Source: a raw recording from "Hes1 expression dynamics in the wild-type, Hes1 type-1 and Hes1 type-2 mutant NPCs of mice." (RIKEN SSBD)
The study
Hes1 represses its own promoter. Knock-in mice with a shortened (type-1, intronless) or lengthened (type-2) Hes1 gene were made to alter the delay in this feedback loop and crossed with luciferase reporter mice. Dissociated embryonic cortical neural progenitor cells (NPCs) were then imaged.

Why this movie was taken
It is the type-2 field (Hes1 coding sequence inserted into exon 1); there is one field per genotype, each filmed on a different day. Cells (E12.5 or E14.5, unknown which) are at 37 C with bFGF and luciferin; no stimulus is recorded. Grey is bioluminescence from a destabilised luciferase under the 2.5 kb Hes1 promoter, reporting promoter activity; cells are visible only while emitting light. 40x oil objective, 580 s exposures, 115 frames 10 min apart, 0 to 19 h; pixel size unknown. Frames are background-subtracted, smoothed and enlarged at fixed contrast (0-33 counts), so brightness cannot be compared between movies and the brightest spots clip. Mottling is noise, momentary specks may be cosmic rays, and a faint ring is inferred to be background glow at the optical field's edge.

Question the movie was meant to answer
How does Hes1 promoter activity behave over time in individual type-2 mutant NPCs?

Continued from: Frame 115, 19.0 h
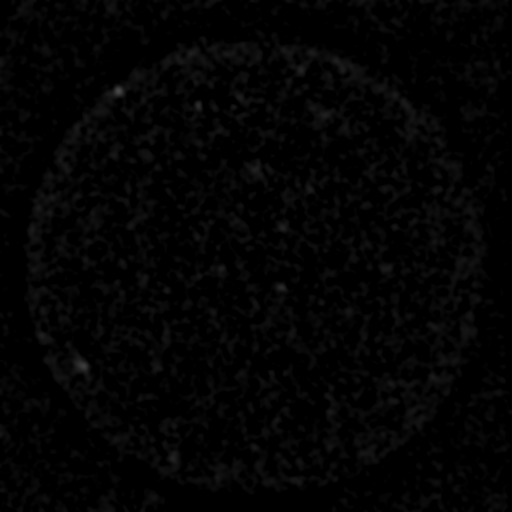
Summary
Hes1 protein shuts down its own promoter after a delay, and the promoter is freed again as the short-lived protein decays. In these type-2 progenitors, the luciferase reporter shows promoters switching up and down cell by cell, without shared timing. One central cell climbed until its signal clipped at about 1 h and, judged from the unclipped light around it, kept rising to roughly eight times its starting level by about 3.5 h. It declined steadily from about 5 h, fell below the ceiling by 8.5 h and was dim at 9.8 h, probably as repression built or activation weakened. Others rose and fell within 1.5-3 h, and a few positions lit up again after going dark. The compact upper-left cell rose from 1 h to a peak near 6 h and then faded slowly to the end; the outer lower-left cell did the same with a peak near 10 h. The number of lit cells was highest around 4-6 h and fell to about four by 19 h. Some cells still reactivated at 13-17 h, but the wild-type and type-1 fields kept emitting to their ends and had more elongated, moving cells, so the late run-down probably owes something to the health, attachment or focus of this culture.

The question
Partly answered. Promoter activity in type-2 cells is dynamic, unsynchronised and very uneven. Prolonged episodes occur: the central cell stayed above half its estimated peak for nearly 5 h, and the compact upper-left and outer lower-left cells for longer. Short pulses also occur, and some repeat. The inner cell of the upper-right trio peaked at about 3.2 and 5.5 h, and the outer upper-right cell at about 6.7 and 9.8 h, both close to the 2-3 h cycle reported in wild-type neural stem cells [PMC4523821]. Others were slower: the cell that pulsed at 1.3 h returned only near 7.4 h. No cell shows a sustained, regular rhythm. Among spots of similar brightness, the wild-type field also contained episodes of 4 h or more, about as often once cell movement was allowed for, so long episodes cannot be blamed on the altered delay. One field per genotype, different brightness and movement, clipping and uncertain cell identity all limit the comparison.

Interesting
1. Some promoters rise and fall as slow hills rather than short pulses, including the compact upper-left cell (1 h to the end, peak near 6 h) and the outer lower-left cell (peak near 10 h). Weak repression or strong activation, such as Notch signalling, could explain this. Lengthening a Hes gene can also lower its protein rather than only delay it: an intron added to Hes7 cut transcripts short, reduced Hes7 protein and raised transcription of the gene [PMC4173035]. Whether that applies to Hes1 type-2 is a guess. Moderately sure of the slow hills, not of one continuous cell. Test: unclipped traces with tagged Hes1, then a Notch inhibitor.

2. The upper-left edge cell may swing slowly: a peak near 1.5 h, dimmer around 7 h, its highest peak near 11 h, faded by 15.3 h, and a weaker return after 16.7 h to about a quarter of that peak. This could be slow feedback or cell-cycle influence. Low confidence. Test: longer traces with a cell-cycle reporter.

3. The "extension" of the surging cell may be a neighbour. Its rounded spot at 6.2 h lies almost where a compact signal flares at about 15.0-15.5 h and appears again by 19.0 h, after the surging cell went dark. A thin, process-like line at 4.2 h means both may be present, and cell movement is possible. Moderate-to-low confidence. Test: a constitutive membrane label; Delta-Notch exchange between touching cells could then be examined.

